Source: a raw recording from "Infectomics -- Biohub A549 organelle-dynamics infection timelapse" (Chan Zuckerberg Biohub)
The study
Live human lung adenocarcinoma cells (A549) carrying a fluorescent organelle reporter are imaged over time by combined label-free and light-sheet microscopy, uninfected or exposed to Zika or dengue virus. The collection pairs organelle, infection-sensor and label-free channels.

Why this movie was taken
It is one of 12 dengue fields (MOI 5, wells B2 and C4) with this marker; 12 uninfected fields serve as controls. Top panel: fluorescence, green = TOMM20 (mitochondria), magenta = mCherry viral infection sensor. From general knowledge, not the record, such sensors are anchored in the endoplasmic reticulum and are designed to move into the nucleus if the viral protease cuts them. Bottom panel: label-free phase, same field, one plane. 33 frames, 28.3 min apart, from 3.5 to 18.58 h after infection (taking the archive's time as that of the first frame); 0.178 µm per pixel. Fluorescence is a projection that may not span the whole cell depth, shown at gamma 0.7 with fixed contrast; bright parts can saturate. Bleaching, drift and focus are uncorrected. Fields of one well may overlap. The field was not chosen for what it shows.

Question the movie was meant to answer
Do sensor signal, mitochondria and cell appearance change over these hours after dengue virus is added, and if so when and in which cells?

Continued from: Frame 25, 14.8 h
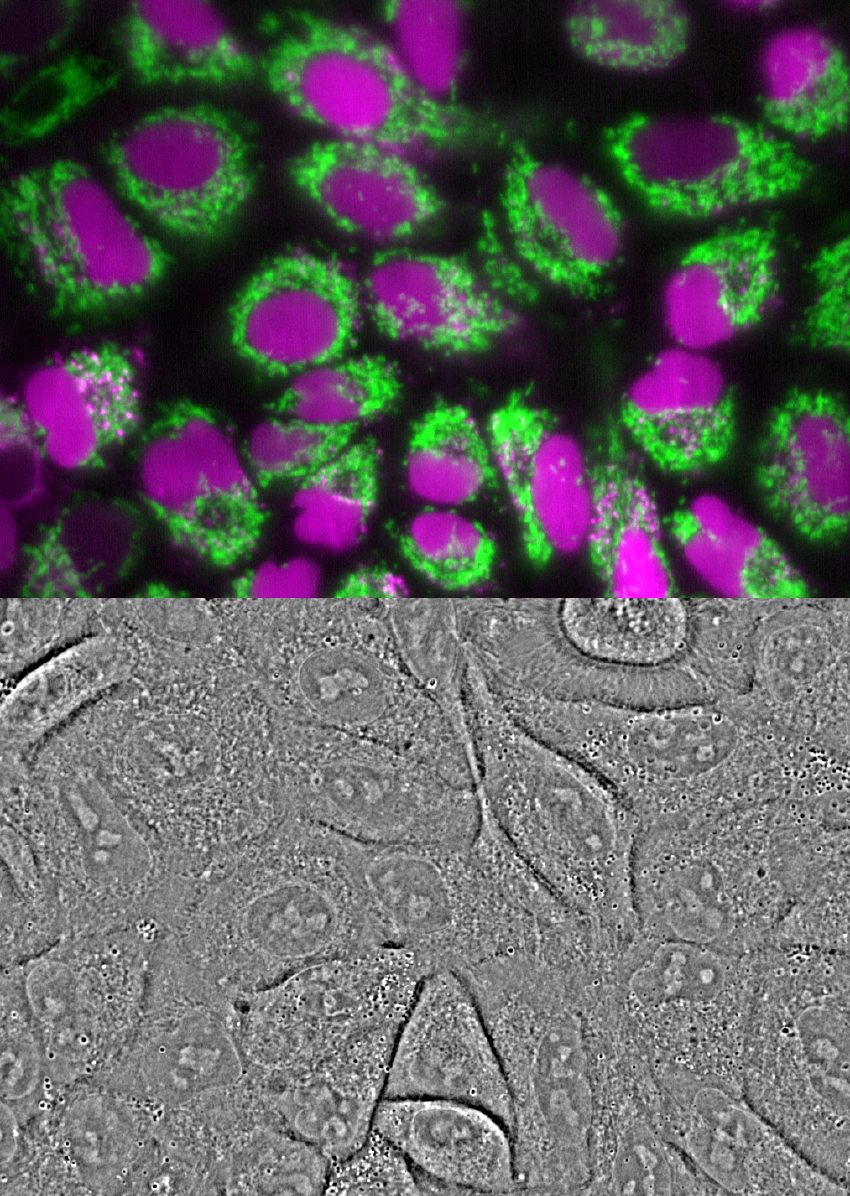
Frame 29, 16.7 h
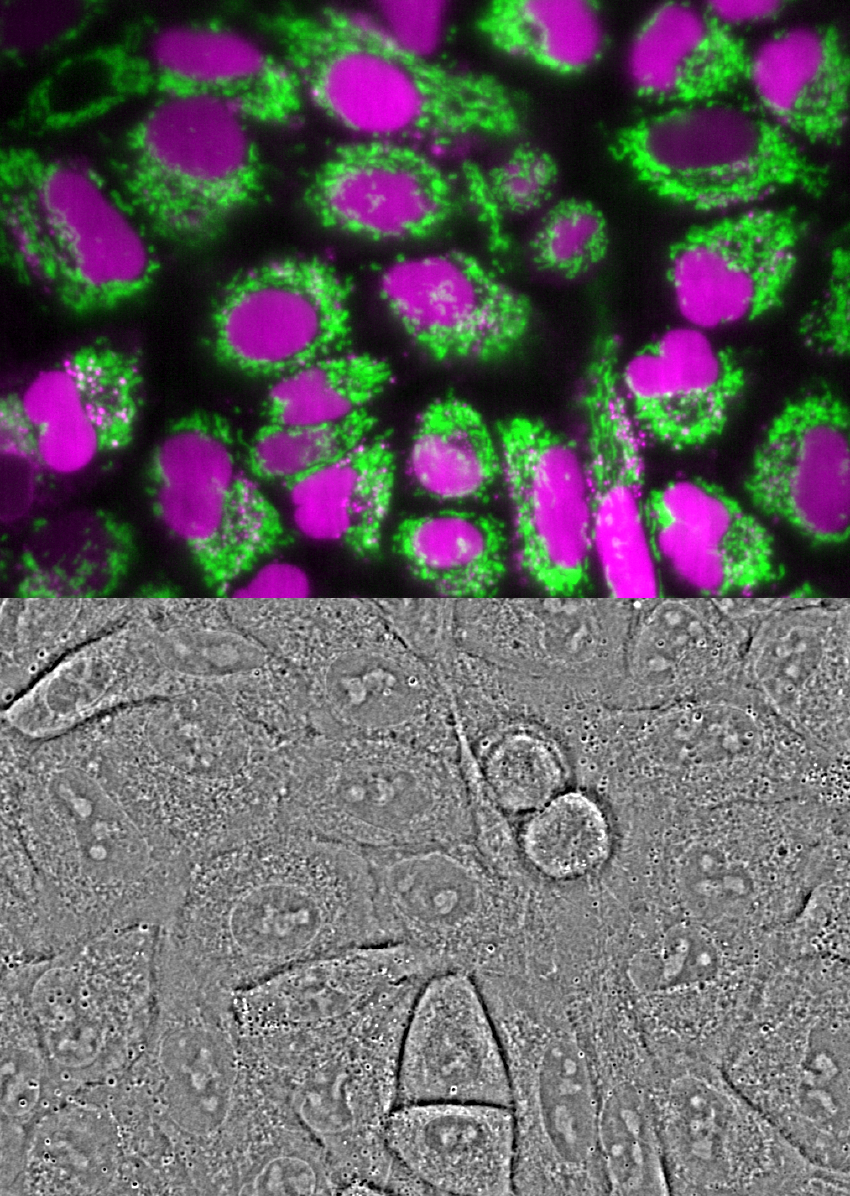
The two most recent divisions finish, so a dense layer with probable viral protease activity is still proliferating. The rounded cell at the top was indeed in mitosis: two daughters are visible by 15.3 h, and they spread with nuclear mCherry restored.

The spindle-shaped cell, the lower of the two granule-rich neighbours, follows quickly. Its nuclear mCherry climbs further until 15.8 h, then by 16.2 h it rounds, its mCherry spreads through the cell and mitochondria scatter into the former nuclear area. By 16.7 h it is two touching spheres, each already gathering mCherry at its centre, more clearly in the lower one. Such rapid recovery again fits re-import into reforming nuclei.

Most interphase nuclei brighten a little further, by roughly a tenth to a half, most in the central daughters, so released mCherry is still accumulating. A few cells, including the broad one at upper right, remain dim; this probably reflects unequal infection or sensor level. The narrow cell at the bottom lines up thin mitochondria along its extended process, probably on microtubules. I see no widespread mitochondrial fragmentation or cell death.

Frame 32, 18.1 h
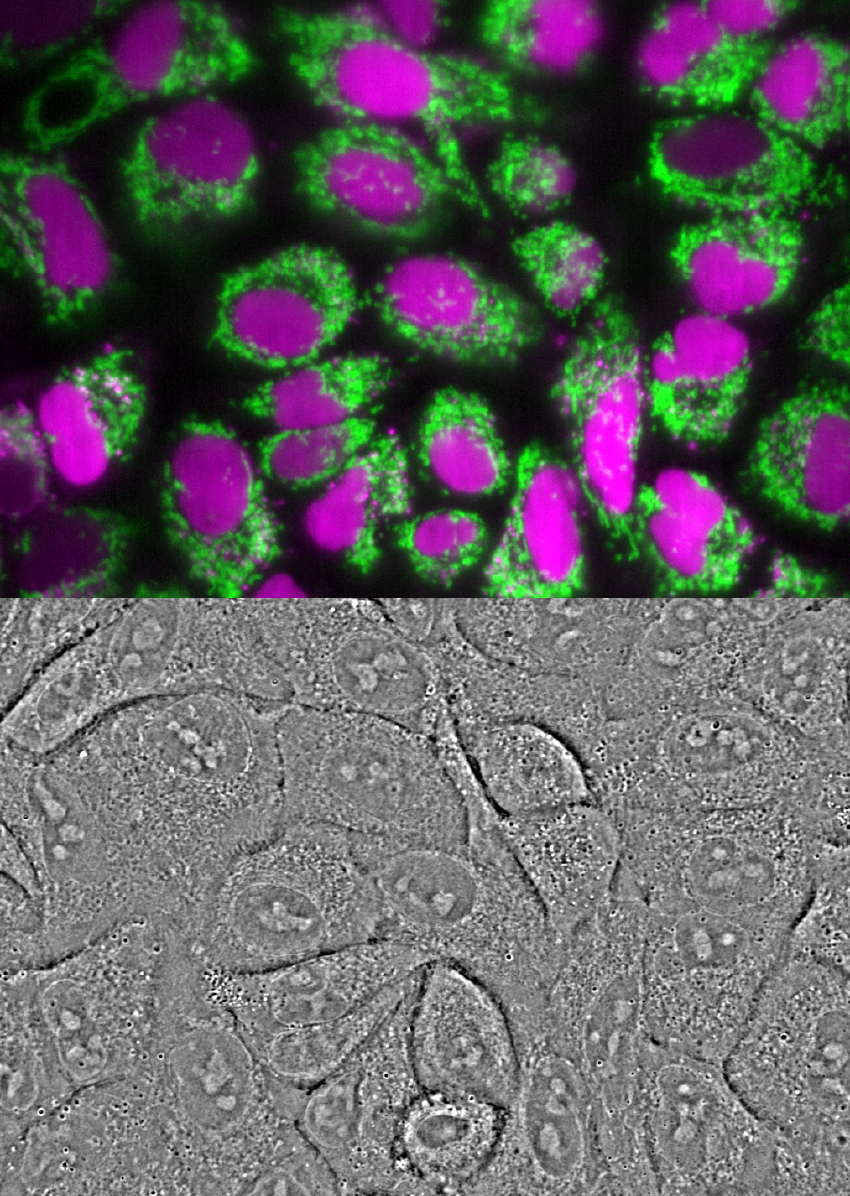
The last division completes, and another cell begins a contraction of uncertain meaning. By 17.2 h the two spheres have nuclei filled with mCherry and mitochondria massed to one side; the lower flattens first, the upper follows. By 18.1 h their nuclear signal has fallen by about a fifth in the lower and a third in the upper, while mitochondria come to lie over both nuclei. Flattening or a shift out of the imaged depth could explain that without loss of sensor.

The lower cell of the thick pair shrinks between 17.6 and 18.1 h into a refractile, ruffled-edged rounded cell. It keeps a distinct mCherry-filled nucleus ringed by mitochondria, so its envelope is probably intact. This could be early mitotic rounding, loss of adhesion or early death; envelope breakdown would favour mitosis.

The narrow cell moves its nucleus forward into its process, where mitochondria spread ahead, probably migration driven by actomyosin and microtubule motors.

The slender upper-left cell has no detectable mCherry in nucleus or cytoplasm, so it probably lacks the sensor and cannot report infection. The broad upper-right cell has a weak signal, but more of it now lies in its nucleus than in its cytoplasm. Mitochondria show no widespread collapse.

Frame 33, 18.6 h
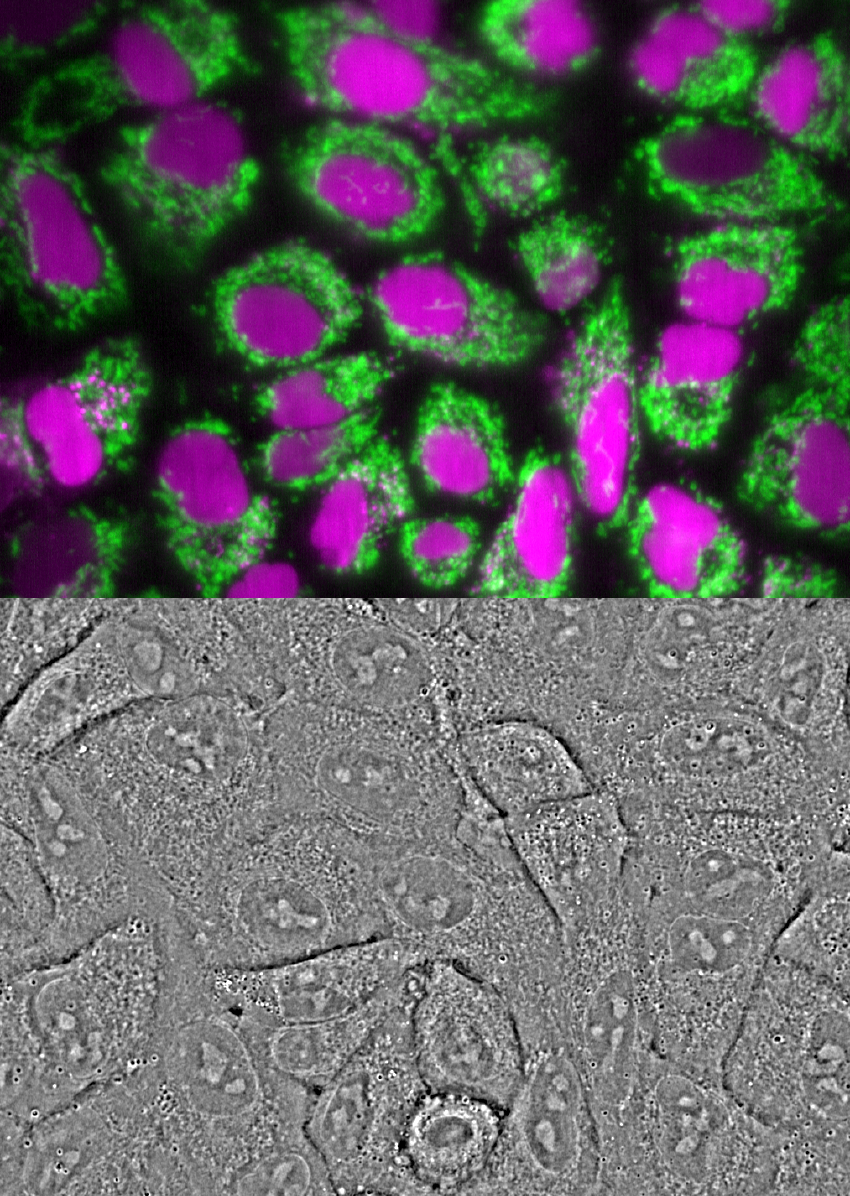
The epithelium ends the movie with most nuclei still filled with mCherry, at about the level reached by 16.7 h, and with no further division. The contracted lower cell of the thick pair stays rounded, with a brighter refractile rim, but keeps a compact mCherry-filled nucleus inside a mitochondrial ring. Its envelope therefore probably remains intact, leaving early mitotic rounding, lost adhesion or early death unresolved.

The spindle cell's two daughters continue flattening. Their nuclei remain pale, especially the upper one, where mitochondria lie across the nuclear area; dilution or a nucleus partly outside the imaged depth still explains this better than sensor loss. In the narrow bright-nucleus cell, a long tubule now crosses the nucleus where mostly short pieces appeared before. Focus may contribute, but it argues against complete mitochondrial fragmentation.

Overall, nuclear mCherry begins creeping up at about 7 to 9 h, is plain by 10 to 11 h and levels off near 17 h, unequally and including in undivided cells. In uninfected fields filmed the same way nuclei stay dimmer than their cytoplasm to the end, so dengue protease activity is the likely cause, although these controls come from a single well. Mitochondria mainly reorganise around division and migration, without collapse beyond what the controls show.

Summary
Dengue translates one polyprotein at the ER, and NS2B-NS3 protease helps cut it. By its expected design, the sensor releases mCherry into nuclei when that protease cleaves it. At 3.5 h these A549 cells have mostly dark or hazy nuclei, with TOMM20-labelled mitochondria packed around them. Until about 8.7 h the cells mainly spread, migrate and divide, but nuclear mCherry is already creeping up in some from about 7 h, close to the 8 h onset reported for a similar reporter (PMC9640912). It is plain in several cells by 10.6 h, in many by 11.5 to 13 h and strong in most by 16.7 h, then levels off.

Division continues throughout. When cells round, mCherry disperses and mitochondria scatter; within roughly half an hour to an hour, several daughter pairs regain nuclear mCherry, probably by re-import of a soluble pool. The daughters of the last division, at about 16.2 to 16.7 h, refill by 17.2 h and then look paler. By 18.6 h the layer is denser, mitochondria remain extensive and no death is certain, although one cell has rounded around a seemingly intact mCherry-filled nucleus.

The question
Sensor signal clearly changes: compare 3.5 and 8.7 h with 11.5, 16.7 and 18.6 h. It rises in most cells, including undivided ones and daughters. In three uninfected fields (one well) nuclei stay at about 0.5 to 0.7 of the surrounding cytoplasm's mCherry throughout, whereas here, and in a second field of the same dengue well, most nuclei come to outshine their cytoplasm. Dengue protease cleavage is therefore the likely cause. Cells differ: the broad granule-rich cell at upper right stays dim, yet its nuclear signal nearly triples as its cytoplasm fades; a cell at the left edge keeps a dim nucleus inside a brighter mCherry rim to about 17.6 h; the slender upper-left cell seems to lack the sensor and says nothing. Mitochondria change mainly with division, migration and nuclear shape. There is no widespread collapse and no clear difference from controls, though subtle shortening cannot be judged in this projection. Cell appearance changes chiefly through mitosis and crowding, without clear cytopathic change.

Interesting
1. Cells with nuclear mCherry complete mitosis, at about 12.5, 13.4 and 16.7 h. Probable protease activity may therefore be compatible with cycling, and division may pass viral RNA and proteins to daughters. I am confident of the divisions and fairly confident of infection. Lineage tracking with viral RNA or NS3 staining would test inheritance.

2. Several bright nuclei are indented or lobed at 16.7 to 18.6 h, often with mitochondria massed beside the indentation. Virus-remodelled ER could press on them, since Zika and West Nile replication vesicles cluster on one side of the nucleus in A549 cells (PMC13288479). However, the left-hand cell with the brightest bilobed nucleus was already divided by a cleft at 3.5 h, before any sensor rise, and recent division or crowding could explain others. Confidence is low. Scoring undivided cells against controls, with ER, dsRNA and lamin labels, would help.

3. Refractile granules fall by roughly 40% between 3.5 and 16.7 h. Dengue can consume lipid droplets by autophagy (PMC3185800), but uninfected fields lose between about a sixth and 40% over the same hours and a second dengue field loses less than this one, so the decline is not evidence of infection; nutrition, migration or focus may drive it. Lipid-droplet dye in infected and control cells would test for a smaller viral effect.

